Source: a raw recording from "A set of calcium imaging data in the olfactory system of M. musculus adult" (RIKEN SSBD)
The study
In vivo two-photon calcium imaging of the adult mouse olfactory system (sensory neuron cell bodies, their axon terminals in glomeruli, and mitral/tufted cells), comparing activity during nasal airflow and during odors at several dilutions.

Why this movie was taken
It is one recording of an odor series, in a living, tracheotomized mouse. GCaMP3 (brighter when calcium rises) is in mitral/tufted cells, probably dendrites in glomeruli (inferred). Odor: guaiacol 1:1000 (dilution from the file name). Artificial sniffing, one cycle per 0.6 s (inferred). Both panels show the same 509 x 509 µm field. Left: fluorescence, gray. Right: dF/F against the mean of 48-53 s; black no change, red +30%, yellow +80%, white +150% or more, blue -25%, cyan -50%. 88 frames, 0.429 s apart, 3-frame running mean, covering 39.9-77.3 s of an 81 s recording. Odor onset is not recorded; about 55 s is inferred from signal timing in sampled trials of the series, and the end is unknown. No motion or bleaching correction; single sniffs are not resolved and flicker may be aliasing.

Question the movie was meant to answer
Does mitral/tufted cell calcium change around the odor period, and if so where, in which direction and for how long?

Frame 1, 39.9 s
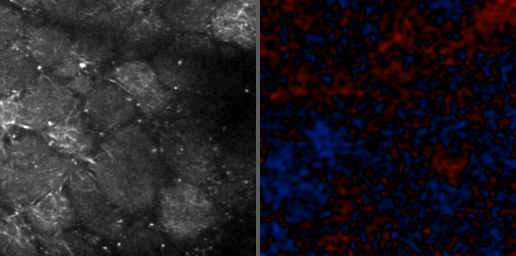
Mitral and tufted cells, the output neurons of the olfactory bulb, fill this field with what are probably their apical dendritic tufts. The tufts pack into rounded glomeruli, some with brightly labelled branches and others with only a faint, even haze; bright processes run along the borders between them. Each glomerulus normally collects axons from sensory neurons expressing one odorant receptor. These axons release glutamate onto the tufts, while periglomerular and short-axon cells inhibit within and between glomeruli, so an odor can raise calcium in some glomeruli and lower it in others. GCaMP3 reports that calcium, an indirect measure of firing and dendritic depolarization. Guaiacol, drawn in by artificial sniffing, will test which glomeruli are driven or suppressed, and for how long.

At 39.9 s, well before the inferred odor onset, the network is near its resting state. Calcium departs only weakly from the reference: slightly low across one group of adjoining glomeruli, slightly high in a few patches elsewhere, including the brightly labelled glomerulus at the field's corner. Such drift could be spontaneous or airflow-driven activity, since nasal airflow itself can excite sensory neurons. The band-like pattern could instead come from line scanning across sniff phases, or from slight tissue motion, so I would not call any glomerulus responsive yet.

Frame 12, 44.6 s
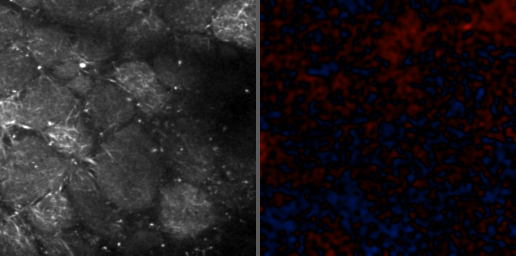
The mitral/tufted network is still fluctuating around its resting level, with no sustained response in any glomerulus. The adjoining glomeruli that sat slightly low at 39.9 s were not stably suppressed: within half a second part of this group had moved slightly above reference, then it sank and rose weakly again near 42.0 s and 43.8 s, and was back close to baseline by 44.6 s. The brightly labelled corner glomerulus waxes and wanes too, on its own schedule, peaking near 39.9, 41.6, 43.3 and 44.6 s. Both rhythms repeat about every 1.5 s, which is how a 0.6 s sniff should appear when sampled every 0.43 s.

At 43.8 s the weak rise ends roughly at the border with the large, dim glomerulus beside it, which is imaged on the same scan lines. Scan timing alone therefore does not explain the pattern. Probably some glomeruli follow the sniff-driven airflow more strongly than others, with undersampling turning that rhythm into slow flicker; in awake mice, too, resting activity differs between glomeruli and depends partly on nasal airflow [PMC13116878]. Slight tissue motion could also contribute. A guaiacol response will have to outlast this flicker or exceed it.

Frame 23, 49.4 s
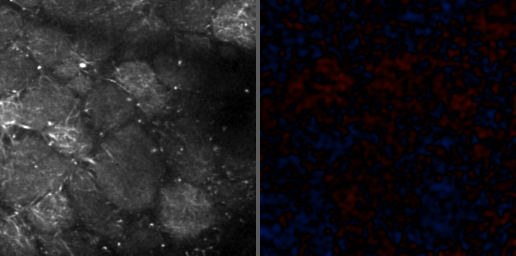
The mitral/tufted network is still in its pre-odor state, and calcium rises only weakly and briefly in a changing set of glomeruli. Near 46.3 s, tufts in one of the large left-hand glomeruli rise slightly. By 46.8 s its neighbour across the bright border processes joins, and near 48.5 s the small, brightly branched glomerulus beyond rises too, as does a separate round glomerulus across the field. All are near reference or slightly below it at 49.4 s.

This sequence could look like activity spreading between glomeruli, but the two separated glomeruli at 48.5 s lie on similar scan lines, so a sniff-locked rhythm sampled at shifting phases is a likelier explanation. The large, dim glomerulus between them stays near or below reference, which still suggests that glomeruli differ in their airflow drive; slight tissue motion remains possible. None shows sustained excitation or suppression, so this flicker remains the baseline for judging guaiacol.

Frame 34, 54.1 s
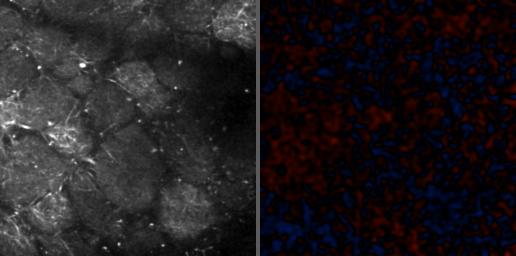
The mitral/tufted network is still following its pre-odor rhythm, and its recurrence makes sniff-locked drive more convincing. The brightly labelled glomerulus near the centre is slightly high at 49.4 s, low at 50.2 s, then high again at 52.4 s and low at 53.2 s, while the round glomerulus below it tends toward the opposite sign. Similar patterns return after 3.0 s, which is seven frames and, if the inferred 0.6 s cycle is right, five sniffs. Spontaneous activity would not be expected to repeat on that schedule, though slight tissue motion driven by the airflow could.

At 54.1 s, tufts across the large left-hand glomeruli and the brightly branched one between them rise weakly. Part of this group was already slightly raised at 51.1 s; the later rise is broader and stronger but still small. It could be an early guaiacol response, or just that sniff phase recurring. The large, dim glomerulus stays near reference, and no glomerulus shows sustained excitation or suppression.

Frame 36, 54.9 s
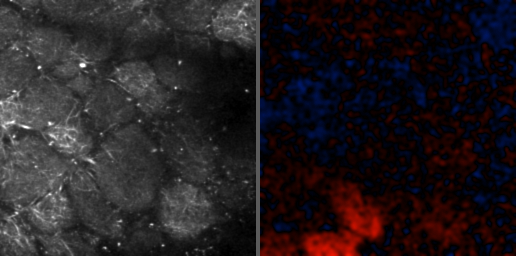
Guaiacol has probably begun to drive the mitral/tufted network, because calcium now rises selectively in two neighbouring dim glomeruli. One lies wedged between the large, dim glomerulus and the small, brightly branched one near the lower border; the other is cut by the field's lower edge. Both are near or below reference through 54.5 s, then reach about +15% and +25% by 54.9 s, well above the earlier flicker. Sensory neurons tuned to guaiacol are probably releasing glutamate onto these tufts. The three-frame averaging blurs the exact onset.

Glomeruli beside them stay close to reference, and the round one on the same scan lines rises only weakly. This glomerular selectivity argues against scan timing or whole-tissue motion. The weak rise at 54.1 s had retreated to the lower large left-hand glomerulus by 54.5 s, so it now looks more like sniff rhythm than an early response. The upper left-hand tufts and the corner glomerulus are slightly low, but within earlier flicker, so inhibition is not yet shown.

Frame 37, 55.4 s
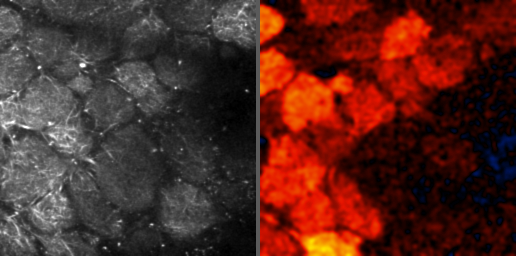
Guaiacol now very probably excites much of the mitral/tufted network, but not all of it. Tufts in both large left-hand glomeruli, the left-edge glomeruli, and several near and above the centre rise to roughly +20-50% within one frame, ending sharply at glomerular borders. The glomerulus at the lower edge climbs to about +70%, while its wedged neighbour reaches only about +25%, so glomeruli differ in strength as well as timing. Broad receptor recruitment at this dilution, with sensory axons releasing glutamate onto many tufts, is the likeliest drive; mitral/tufted output could add to it through dendritic excitation.

The large, dim glomerulus and the round one near the lower border stay near reference. The brightly branched one between the two large left-hand glomeruli rises only to about +17%, whereas the small branched one near the lower border reaches about +30%. The weak ones may receive less guaiacol-sensitive input, respond later, or have their input cancelled by inhibition. Slightly low calcium far to the right is not yet convincing suppression.

The lower glomeruli's apparent lead over the upper ones, seen at 54.9 s, may partly reflect scan order, although their lead over neighbours on the same lines does not.

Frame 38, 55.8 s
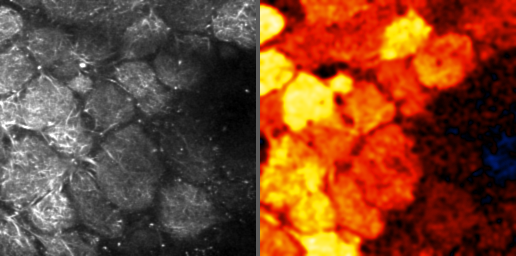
Guaiacol excitation is both strengthening and recruiting more of the mitral/tufted network. Tufts in the upper large left-hand glomerulus, its small neighbour, the left-edge glomeruli, the lower-edge one and one near the top climb to roughly +75-110%, while the brightly branched glomerulus between the two large left-hand ones reaches about +40%. Odor building up at the receptors, with calcium summing in the tufts, probably drives this rise.

The large, dim glomerulus jumps from near reference to about +30-40%, so its earlier silence was a delay, not missing or cancelled input. Less sensitive receptors or early inhibition could delay it; its neighbours were already active on the same scan lines. Thin branches now stand out inside it, suggesting that its tufts respond or are labelled unequally.

The round glomerulus near the lower border rises only weakly, so selectivity persists. The dim far-right tissue stays slightly low, but its weak fluorescence makes suppression uncertain.

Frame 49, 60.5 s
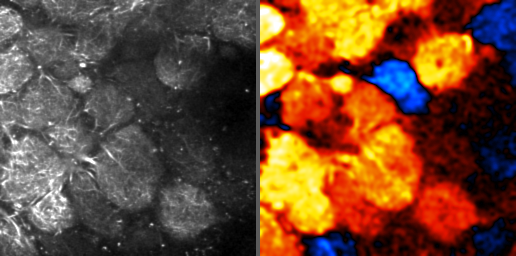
Guaiacol's broad excitation has split into sustained, transient and suppressed responses. Most excited tufts peak between 56.2 and 57.5 s. The left-edge glomeruli and lower large left-hand glomerulus then stay strongly raised, while the upper left-hand one falls from about +140% to about +40%. A glomerulus near the top is more transient still: it reaches about +125% at 56.6 s and is down to about +13% by 60.5 s.

The bright glomerulus near the centre falls from about +35% through reference shortly before 57.9 s to roughly -35%, and its branches fade. The lower-edge and corner glomeruli also rise, then drop to about -20% and -15%, so even the early, strong lower-edge response did not last. Declining drive could return calcium to baseline, but this undershoot requires loss of resting, perhaps airflow-driven, activity. Periglomerular inhibition of tufts or sensory terminals is likely; sensory-neuron depolarization block or post-excitatory hyperpolarization could contribute. In awake mice, too, mitral/tufted suppression in some glomeruli grows as excitation of others grows [PMC11908152]. Sharp borders with still-excited neighbours argue against focus drift or bleaching.

The round lower glomerulus climbs to about +30% by 57.5 s, roughly a second after many others, so it is a delayed responder.

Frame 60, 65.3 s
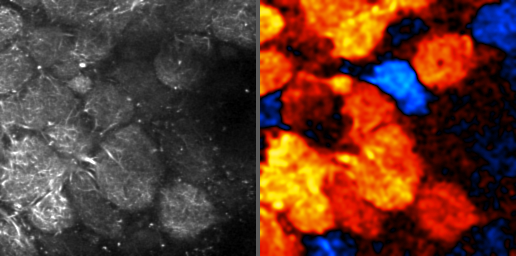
Guaiacol's excitation is now fading at a different rate in each glomerulus, while suppression holds. The lower left-edge glomerulus falls most, from about +120% to +45%, and the upper left-edge one from about +125% to +70%, so my calling the left-edge response sustained was premature. The upper large left-hand glomerulus slides from about +40% to +18%, and the tufts between it and its lower partner return to near reference. The lower partner loses only about a quarter of its response, and the large, dim glomerulus and the round one below it less than a fifth.

The decline takes seconds, slower than GCaMP3 typically decays, so it probably tracks falling drive: sensory-neuron adaptation, depression or presynaptic inhibition of their terminals, or waning odor. After a 30 s odor in other mice, reduced glomerular responses were traced mostly to sensory neurons in the nose, not to their synapses [PMC4585128], which favours adaptation. The unequal rates argue against uniform bleaching.

The central glomerulus stays near -35%, and the corner and lower-edge glomeruli also remain low. Their inhibition therefore does not simply scale with their neighbours' excitation. A narrow region at the left edge sinks slightly further, to about -10%. Persistent suppression without rebound fits continuing odor, but a long aftereffect remains possible.

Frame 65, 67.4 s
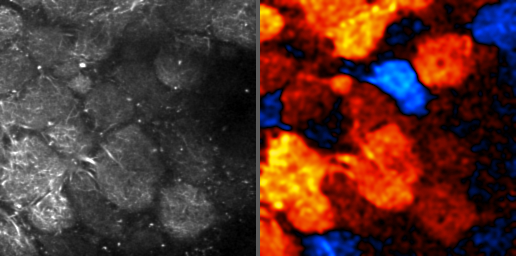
Guaiacol-driven excitation is now falling away faster in a subset of glomeruli, possibly the first sign that odor drive is ending. Until 67.0 s most tufts only waver; the lower left-edge glomerulus steadily loses calcium, ending near +20%, and the small one above the upper left-hand glomerulus fades too. Then, within one frame, the glomerulus above the large, dim one, the wedged one and the round lower one fall from about +25% to about +15%, and the large, dim one drops from near +50% to roughly +40%. The stability I noted in the large, dim and round glomeruli has therefore ended.

A dip at 66.1 s in these two recovered by 66.6 s, but this drop is larger and wider. Odor removal is plausible, with less sensitive inputs failing first, though a sniff-phase trough remains possible. The lower large left-hand glomerulus and the main one near the top hold near +60-65%, arguing against whole-tissue movement.

Suppression barely changes, so inhibition either still has its drive or outlasts it.

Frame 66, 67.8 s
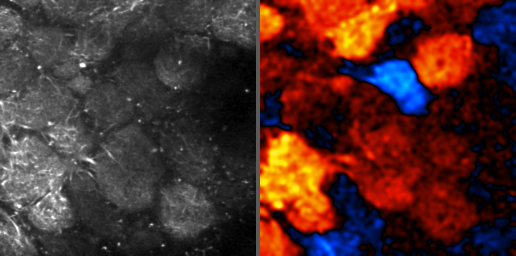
Guaiacol-driven excitation is now collapsing in the less strongly driven glomeruli, making odor offset more likely than a sniff-phase trough. The large, dim glomerulus halves from about +40% to +20%, with its upper and lower parts falling by about the same amount. The wedged glomerulus passes through reference to slightly below, and a small one above the left-hand group also fades, from about +45% to +28%. Such a fall within one frame is consistent with glutamate release stopping and GCaMP3 unloading, though three-frame averaging smears the timing.

The large, dim glomerulus joined late and is lost early, as expected if its receptors need more odor. The wedged one was among the first recruited, so my idea that less sensitive inputs fail first does not fit it; inhibition outlasting excitation probably pulls it down.

The lower large left-hand, top and upper right-hand glomeruli hold their calcium. Suppression weakens slightly in the corner glomerulus and left-edge region, perhaps an early release, but the central and lower-edge glomeruli stay low.

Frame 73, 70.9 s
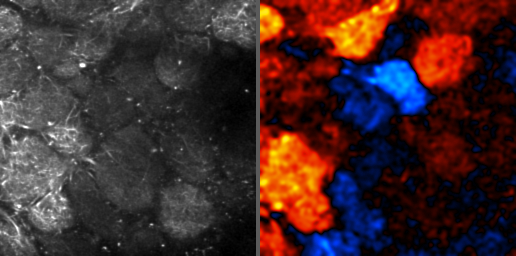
The mitral/tufted network is probably now past guaiacol offset: the weaker glomeruli swing from excitation to undershoot while the strongest stay active. Within one frame, by 68.3 s, the dim glomerulus above the large, dim one drops from slightly raised to below reference, then holds near -10%; the wedged one deepens to about -13%. The large, dim glomerulus reaches reference by 68.7 s and stays within a few percent of it. The round lower one declines more slowly, nearing reference by 70.4 s.

Falling below rest implies that resting, probably airflow-driven, activity is still reduced, by lingering inhibition, sensory-neuron after-effects or post-excitatory hyperpolarization. The lower large left-hand, top and upper right-hand glomeruli decline only slowly, perhaps because their sensitive receptors still detect residual odor.

Release is also visible. The corner glomerulus returns to reference by 68.7 s and the narrow left-edge region slightly above it, while the brightly branched glomerulus between the large left-hand ones rises from near zero to about +12%. Both left-edge glomeruli, which had been fading, turn upward, the upper one from about +48% to +61%. Fading inhibition or sensory neurons recovering from adaptation could do this. The central and lower-edge glomeruli remain suppressed, so inhibition does not lift uniformly.

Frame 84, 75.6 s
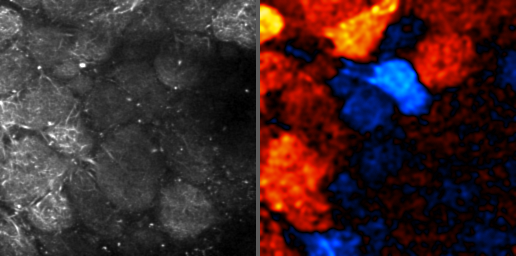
The mitral/tufted network is now relaxing slowly and unevenly after the probable end of guaiacol. Tufts in the lower large left-hand glomerulus slide from about +50% to +32%, and those near the top and upper right also lose a little calcium. Several seconds of such decline is slower than GCaMP3 unloading, so these glomeruli probably still receive input, perhaps from lingering odor or sensory neurons that stay active. The upper left-edge glomerulus goes the other way, climbing from about +61% to +80%; its drive may be recovering as residual odor falls or inhibition fades.

The wedged glomerulus recovers from about -12% to within 5% of reference. Frames 3.0 s apart, which should share a sniff phase, show the same recovery, so sniff rhythm is an unlikely cause. Its undershoot was therefore transient, consistent with fading inhibition or post-excitatory hyperpolarization. Bleaching would not produce these rises.

The central glomerulus, by contrast, stays near -35%, and the lower-edge one near -25%. Suppression in the central one has lasted over 15 s, and the small sniff-rate flicker it showed before the odor is now lost, while the round glomerulus still flickers. That suggests its airflow-driven input or the tufts' response to it is shut down. Upper left-hand tufts brighten slightly, barely beyond flicker.

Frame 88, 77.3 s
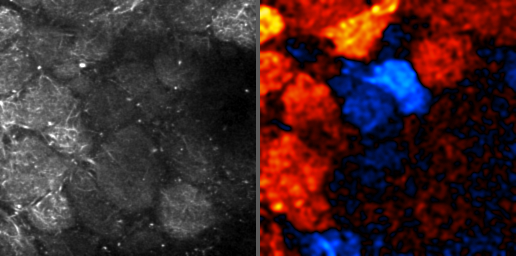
The mitral/tufted network is still recovering unevenly at the end of the movie, and one glomerulus becomes more active again long after the probable end of guaiacol. Tufts in the upper large left-hand glomerulus sit near +13% at 76.0-76.4 s, then climb to about +27% by 77.3 s. The rise stops at the glomerulus's borders while its lower partner slips to about +27% and the upper left-edge glomerulus falls from about +87% to +73%, so focus drift is unlikely. The corner glomerulus and the round lower one, which follow the sniff rhythm, jump by about 10% or more over the same two frames. A shared airflow event or sniff-phase peak is therefore the likelier cause, perhaps acting on a glomerulus that fading inhibition has made responsive again. A spontaneous burst is also possible, and the movie ends before showing whether the rise lasts.

The wedged glomerulus is now near reference, completing its recovery. The central glomerulus stays near -35% and its dim neighbour near -15%, while the top glomeruli remain raised. Guaiacol therefore probably changed calcium in both directions, with some glomeruli still displaced more than 20 s after the response began.

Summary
In the olfactory bulb, sensory axons release glutamate onto mitral/tufted tufts within glomeruli, while local interneurons inhibit tufts and axon terminals. GCaMP3 here reports calcium in what are probably those tufts. From 39.9 to 54.5 s the network only flickered weakly, with many glomeruli repeating about every 1.5 s, as expected for a 0.6 s sniff sampled at this frame rate. From 54.9 s calcium rose in two dim glomeruli, then within a second in much of the field, with most excited tufts peaking at 56.2-57.5 s. By 60.5 s responses had diverged: some glomeruli stayed high, others declined, one near the top had nearly lost a large transient, and the central, corner and lower-edge ones had risen and then fallen below rest. Excitation faded unevenly, and from 67.4 to 68.7 s weaker glomeruli lost it quickly, probably because odor ended. The corner glomerulus recovered by then, and the upper left-edge one began to climb again. At 77.3 s the central and lower-edge glomeruli were still suppressed, while several left-hand and top glomeruli remained raised.

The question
Largely answered for this field. Calcium clearly changes around the inferred odor period, in both directions and glomerulus by glomerulus; compare 54.1 s with 60.5 s. The large, dim glomerulus was excited for about 13 s, from 55.8 to 68.7 s. The lower large left-hand and top glomeruli were raised from about 55.4 s to the movie's end. The central glomerulus was below rest from about 57.9 s to the end, near -35% at 60.5, 67.8 and 77.3 s, and lost its sniff-rate flicker. Sharp borders between opposite changes, and almost no tissue drift, argue against bleaching or whole-field motion. Two other guaiacol trials of this field repeat the onset at 54.9-55.4 s, the fast loss near 67-68.7 s and the lasting central suppression, so the pattern is reproducible and tied to trial time. Durations relative to guaiacol remain uncertain, because odor timing is not recorded, and without a blank odor specificity is not established.

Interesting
1. Early recruitment did not predict lasting activity. The wedged and lower-edge glomeruli led at 54.9 s, yet the lower-edge one was suppressed by 60.5 s and the wedged one undershot after 67.8 s. Fast excitation followed by slower inhibition could explain this. The wedged undershoot recurs in both other trials; the lower-edge suppression is weaker in one and absent in the other. The mechanism is a guess; recording sensory terminals alongside tufts while blocking GABA receptors would test it.

2. The upper left-edge glomerulus, among the strongest responders, faded to about +48% at 68.2 s, then climbed to about +87% by 76.4 s after the probable offset, while most others declined. It may have been held down during the odor by inhibition or sensory-neuron depolarization block, and released as odor waned. The rise is clear here and in one other trial, but in the other it only levels off; a dilution series and sensory-terminal imaging would separate the causes.

3. The upper large left-hand glomerulus rose from about +13% to +27% in the last second, together with the corner and round glomeruli. A shared airflow event or sniff-phase peak is likely, but inhibition lifting or a spontaneous burst may contribute. One other trial ends with a similar rise and one does not. I am unsure; longer recordings with airflow stopped or continued would distinguish them.

